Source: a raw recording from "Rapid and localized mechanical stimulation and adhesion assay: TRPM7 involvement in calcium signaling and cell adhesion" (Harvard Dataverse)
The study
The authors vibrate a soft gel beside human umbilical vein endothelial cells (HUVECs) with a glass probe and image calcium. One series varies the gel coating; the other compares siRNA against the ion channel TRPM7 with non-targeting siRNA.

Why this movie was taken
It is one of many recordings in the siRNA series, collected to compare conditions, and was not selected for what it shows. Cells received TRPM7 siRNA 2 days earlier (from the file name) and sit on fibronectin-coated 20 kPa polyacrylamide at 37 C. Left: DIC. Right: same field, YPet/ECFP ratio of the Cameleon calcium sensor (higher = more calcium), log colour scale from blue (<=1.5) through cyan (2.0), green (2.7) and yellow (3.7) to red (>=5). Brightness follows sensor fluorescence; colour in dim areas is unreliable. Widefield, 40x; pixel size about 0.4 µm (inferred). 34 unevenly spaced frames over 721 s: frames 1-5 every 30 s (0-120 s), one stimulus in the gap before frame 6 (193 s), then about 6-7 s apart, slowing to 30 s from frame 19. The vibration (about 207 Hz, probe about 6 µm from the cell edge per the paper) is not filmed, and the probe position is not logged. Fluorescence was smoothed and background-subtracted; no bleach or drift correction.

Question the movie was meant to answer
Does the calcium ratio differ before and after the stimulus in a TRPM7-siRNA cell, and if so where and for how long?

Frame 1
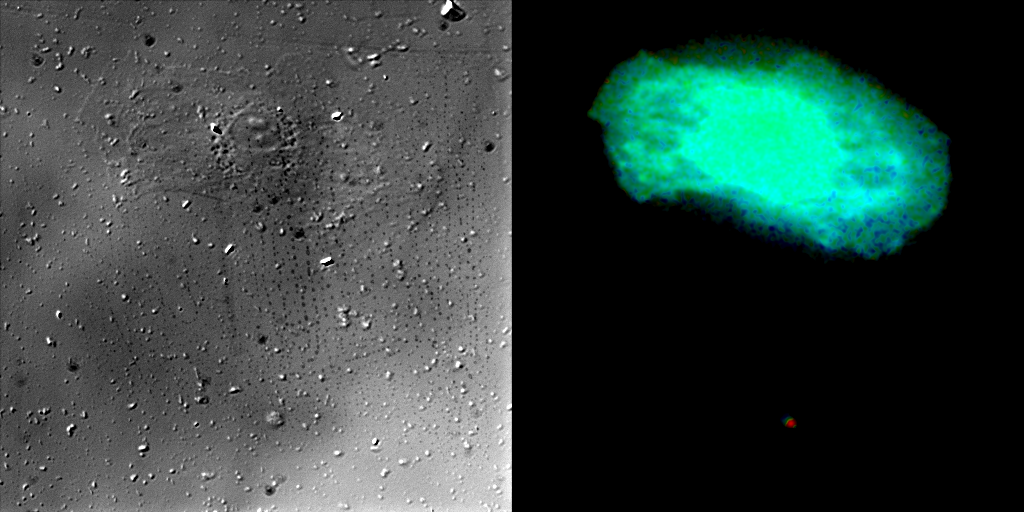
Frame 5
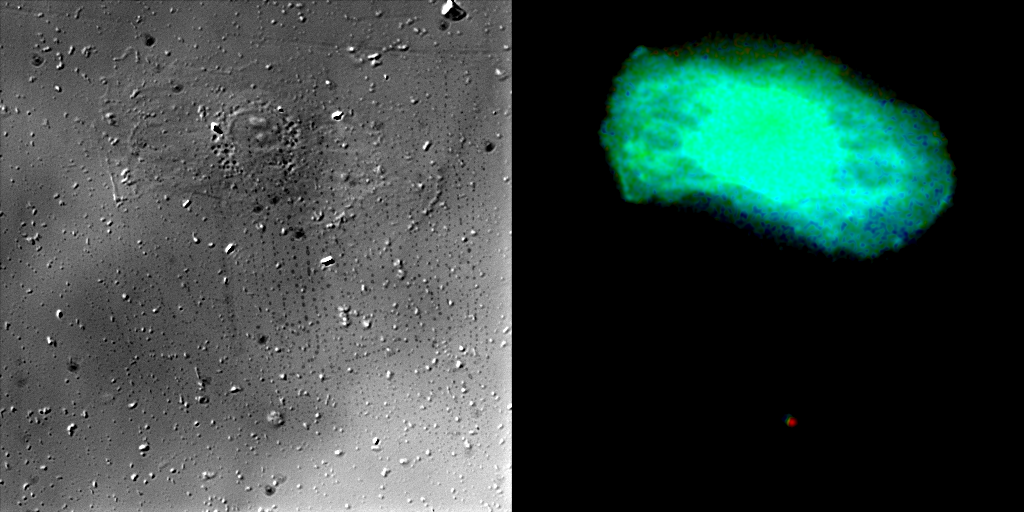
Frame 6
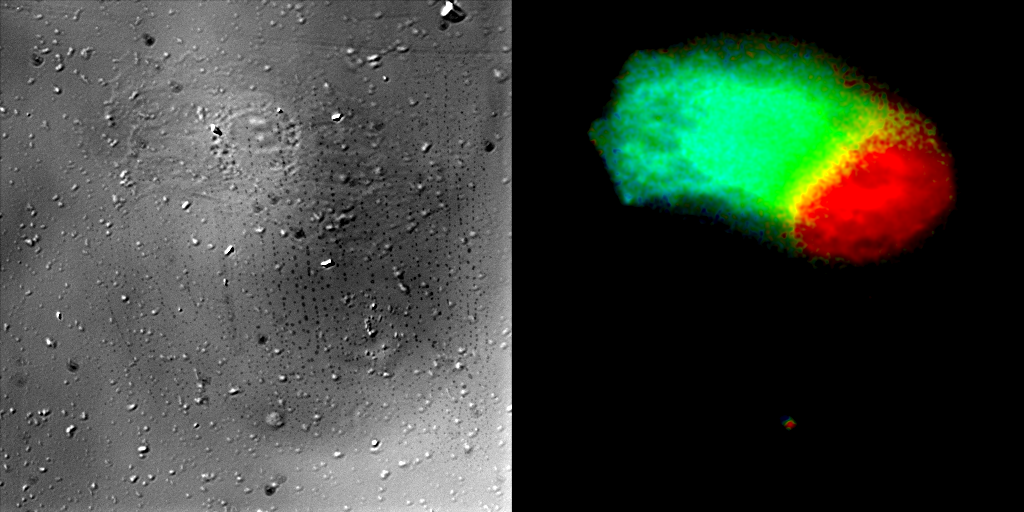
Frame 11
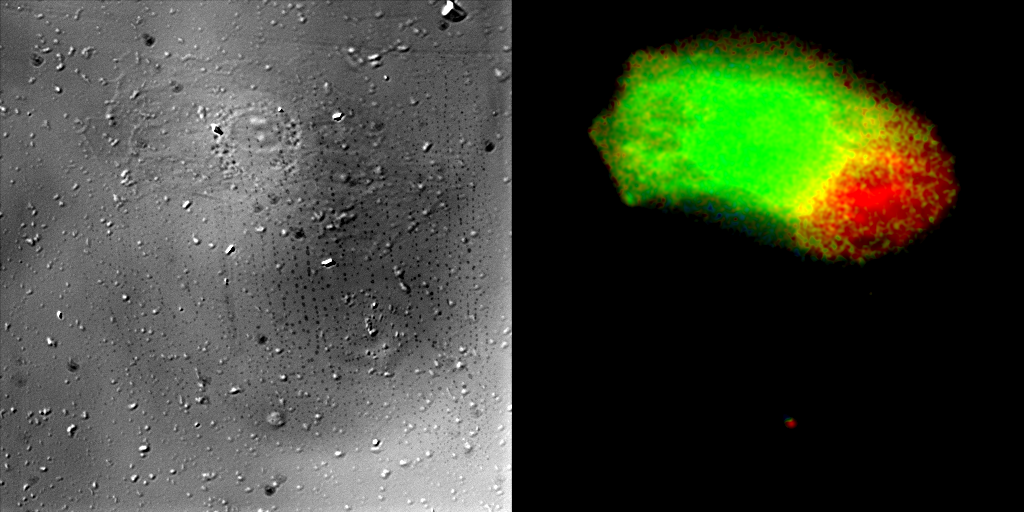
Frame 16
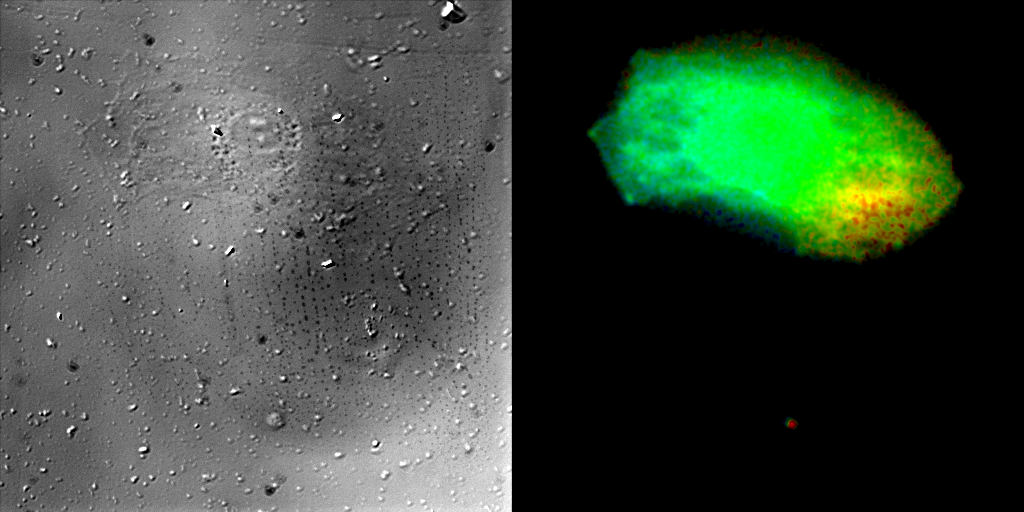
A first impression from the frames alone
A delayed, separate calcium focus fires at the opposite end and fills it within one frame. Seen: about 12 s after the first post-stimulus frame, a compact focus appears in the angular end while lower calcium still separates it from the rounded end. One frame later most of that end is at the scale ceiling, and it falls to about 3 within roughly 13 s more. Inference: the speed and the gap suggest regenerative release from sensitive stores, primed by IP3, by the small preceding rise in calcium, or by tension carried along the cytoskeleton. A delayed opening of plasma-membrane channels in the thin end is also possible. A coincidental spontaneous event is not excluded, because other cells of this dataset show rises before any logged stimulus.

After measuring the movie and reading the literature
Delayed calcium burst at the cell's far end
In one vessel-lining cell, about 12 seconds after imaging resumed following a nearby vibration, a separate calcium burst started in the end opposite the one already flooded, with lower calcium between them, and it had mostly faded within about 20 seconds of filling that end; its cause was not tested.

What was not tested comes first. No inhibitor, calcium-free medium, sham stimulus or fast imaging exists for this cell, so neither the cause of the event nor its link to the vibration can be shown. The event was seen once: 1 of 10 logged stimuli in six movies.

When imaging resumed, the rounded end of this HUVEC was at the scale ceiling and the angular end almost at rest (about 2.3). At 205 s a compact spot stood in the angular end, about 4.9 at its centre and about 2.5 some 64 pixels away. At 212 s most of that end was at the ceiling; by 225 s it was near 3.1 and by 238 s 2.55, while the stimulated end was still about 4. The spot covered about 3,000 pixels, far above baseline noise, and the DIC image neither moved nor defocused over these frames.

At the moment it is seen, no path joins the two hot ends above 2.74. Smoothing, background subtraction or the colour scale could not create such a spot. They do limit what can be said: clipping hides the true peak and spread, widefield projection could hide a thin hot layer over the thick middle, and a 73 s gap plus 6 s sampling hide onset and latency. The upper margin rose slightly in the same frame, so a hidden route is unlikely but open.

The likeliest cause is a sensitive edge releasing or admitting calcium after a messenger spread through the cell. In earlier work from the same group, far-side HUVEC responses to gel vibration were mostly lost with thapsigargin, a PLC inhibitor, or inhibitors of actin and myosin (PMC3203865). Against priming, calcium at the focus rose little beforehand (2.29, 2.31, 2.44). The contour's roughly 2 um/s is no proof of regeneration. ATP-driven local entry is possible.

Chance is a serious rival. A cell in the same dish shows a focal edge rise with no logged stimulus. None of nine other stimuli gave a saturating far focus, and the only comparably strong one left its far end flat. One non-targeting control showed a weak, diffuse late rise at the opposite lobe. Nothing points to TRPM7.

The source paper measures only near the probe and does not describe this. Distant calcium rises after vibration are already published; what is left is one cell whose distant rise began as a delayed, discrete focus. It is a good example to follow with faster imaging, not a finding about these cells in general.

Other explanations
1. Plasma-membrane entry at the thin end (stretch-activated, tension-driven or purinergic), about 22%. For: endothelial Ca2+ influx can start at focal ATP release in caveolae-rich membrane (PMC6297820); the ends' hot centres are about 90 um apart, which ATP could diffuse in roughly 7 s (estimate, 300 um2/s assumed). Against: vibration lasts about 0.2 s (paper), the focus starts at least 12 s after imaging resumed; a diffusing agonist should reach the middle first unless the edge is more sensitive.
2. Coincidental spontaneous edge event, about 17%. For: C9 shows one focal edge rise with no logged stimulus; no repeat after 9 other stimuli. One such event in about 870 s gives roughly 2% for this stimulus, about 20% over ten stimuli; this rests on a single event. Against: timing within 20 s of resumed imaging.
3. Continuous wave hidden by 6 s sampling or by widefield projection through the thick middle, about 9%. For: upper margin rose in frame 8 (2.45 to 2.70). Against: mid-cell 2.5-2.6 in frames 7-8 and no path above 2.74; it would have to pass and decay within about 6 s.
4. Imaging or display artefact, about 2%. Against: stable DIC, smooth rise and fall over several frames.

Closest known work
Nearest opened: PMC3203865 (passages and Results/Discussion). Same group, HUVEC, Cameleon, gel vibration; global responses reach more than 50 um from the probe, where stretch is minimal, and depend on PLC/IP3, ER stores and actomyosin. What is left as new: one cell in which the distant rise starts as a delayed, discrete focus across a lower-calcium gap; this is not described in the passages read, where responses are scored as near/middle/far ratios.
PMC6297820 (opened by passages): caveolin-1 concentrated at part of the endothelial edge; earlier imaging of Ca2+ influx starting at focal ATP release and spreading as a wave. Differs: flow stimulus, not a second site after a local one.
PMC4337650 (opened by passages): membrane force evokes ER release in mesenchymal stem cells, involving TRPM7 and actomyosin. Differs: cell type, oscillations, calcium-free medium; not seen in bovine aortic endothelial cells.
Recalled lead, not found in the search: Isshiki et al. 1998, endothelial Ca2+ waves starting at caveolin-rich edges.

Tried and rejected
Hot bridge along the margins in frame 8: none above 2.74, though the upper margin did rise. Movement, refocus or duplication in frames 6-9: none; refocus across the stimulus gap did occur. Repeat elsewhere: none as a saturating focus. The detector finds the strong near-probe responses and C9's spontaneous focus, but subtracts the whole-cell median and misses weak or diffuse responses (C4, C9's first, NONTARG-D1-C1's first), so its negative covers discrete foci only. Speed as proof of regenerative release: rejected. Tip movement as evidence of pulling: dropped. The 323 s rise as evidence of an excitable site: dropped as too close to noise. TRPM7 specificity: not testable. Literature searches found no published match.

